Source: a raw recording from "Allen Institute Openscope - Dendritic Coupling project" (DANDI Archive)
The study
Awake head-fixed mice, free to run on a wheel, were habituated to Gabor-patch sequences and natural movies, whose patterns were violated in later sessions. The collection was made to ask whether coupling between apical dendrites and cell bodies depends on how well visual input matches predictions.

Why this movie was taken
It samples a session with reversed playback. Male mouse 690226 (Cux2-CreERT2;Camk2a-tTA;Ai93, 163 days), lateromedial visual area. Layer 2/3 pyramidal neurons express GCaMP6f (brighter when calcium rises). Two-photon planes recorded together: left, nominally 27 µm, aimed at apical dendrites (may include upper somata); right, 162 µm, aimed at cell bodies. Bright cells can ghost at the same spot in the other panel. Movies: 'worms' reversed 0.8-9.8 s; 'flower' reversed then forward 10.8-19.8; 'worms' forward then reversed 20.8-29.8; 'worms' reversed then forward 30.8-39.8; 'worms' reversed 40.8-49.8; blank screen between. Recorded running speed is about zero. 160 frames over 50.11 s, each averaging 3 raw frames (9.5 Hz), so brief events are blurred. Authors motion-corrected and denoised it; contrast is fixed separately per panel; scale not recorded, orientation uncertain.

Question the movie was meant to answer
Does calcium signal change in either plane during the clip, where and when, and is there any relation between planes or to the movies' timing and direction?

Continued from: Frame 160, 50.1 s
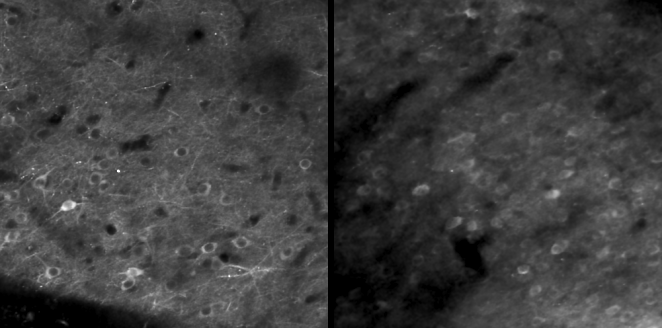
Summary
Layer 2/3 pyramidal neurons combine feedforward input to their basal dendrites and somata with feedback to their apical tufts. Spikes, back-propagation and local dendritic events raise calcium, which GCaMP6f reports. The population starts nearly quiet at 0.0 s and then fires sparsely, in staggered, cell-specific bursts lasting about one to a few seconds, as visual cortical neurons do in other recordings of natural movies [PMC8397750]. A superficial soma bursts at 6.3 s and again at 21.1 and 23.6 s with the same dendrites lit, probably through back-propagating spikes. Deep somata fire in sequence during the reversed flower movie (11.7-14.2 s), and further sets take over through the "worms" movies, for example at 28.0 and 38.8 s. Superficial dendrites light more briefly and in recurring groups: thick edge branches flare together about a dozen times, notably at 2.5, 8.5, 34.7 and 43.8-44.8 s, and one long dendrite lights at 12.9, 24.9 and 48.2 s. Activity continues during blanks and unchanged playback, and the last handover runs into the blank at 50.1 s. Changing movie content probably contributes, but spontaneous firing cannot be excluded.

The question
The movie answers this partly. Calcium clearly changes in both planes: in scattered deep somata (14.2, 28.0, 38.8 s), and in superficial somata and dendrites (6.3, 28.0, 34.7 s). A stable relation between planes is not shown: none of the main recurring dendrite groups follows a deep soma more closely than chance timing would allow. The 17.6 s pairing failed to recur by 24.9 s; at 44.4-45.1 s the dendrite led the soma; and the long dendrite paired with a far-corner soma at 47.9 s had lit twice without it. Some matches beside the dark gap are probably ghosts. Movie timing is also not clearly followed. Several bursts that seem tied to a switch had already begun: the central soma at 9.8 s, a superficial dendrite at 30.6 s and a deep corner soma at 40.7 s. Probable midpoint reversals evoke no population-wide response, and the two fully reversed "worms" clips (0.8-9.8 and 40.8-49.8 s) recruit deep cells no more alike than other stretches of the recording. Direction preference is therefore unresolved.

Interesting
First, dendrites lose calcium signal before their soma. After the 6.3 s burst the superficial edge neuron's dendrites are down to about a quarter by 6.6 s and dark by 6.9 s; its soma, read from its unclipped ghost, is at about half and a quarter. The ring-shaped neuron at 28.0 s shows the same order, and layer 5 somata are also slower than their dendrites [PMC6974354]. This could mean faster clearance or different buffering in thin processes, or spikes that stop invading the dendrites. I am fairly confident of the order, less of the cause. Evoked single spikes with unclipped traces would test it.

Second, the thick edge dendrites behave as one unit, including in the blank at 20.5 s, and their branches converge toward the border of the field. In a Gabor recording of this mouse a day later, the main branches of this group, the long dendrite and the edge neuron's branches again light as separate groups. Each is probably one cell's tree, whose soma lies between the planes or outside the field, so the missing deep partner need not mean local dendritic spikes. Confidence is moderate for the grouping, low for the cause. Volumetric tracing with simultaneous somatic recording, or local NMDA-receptor block, would distinguish them.

Third, the central and upper gap-side deep somata fire together near 17 and 22 s, but the central cell also fires alone near 7 and 10 s and the gap-side cell alone near 44 and 46 s. They may share some input rather than form a fixed assembly. Confidence is low; trial-shuffled correlations over many repeats, then paired recordings, would test this.

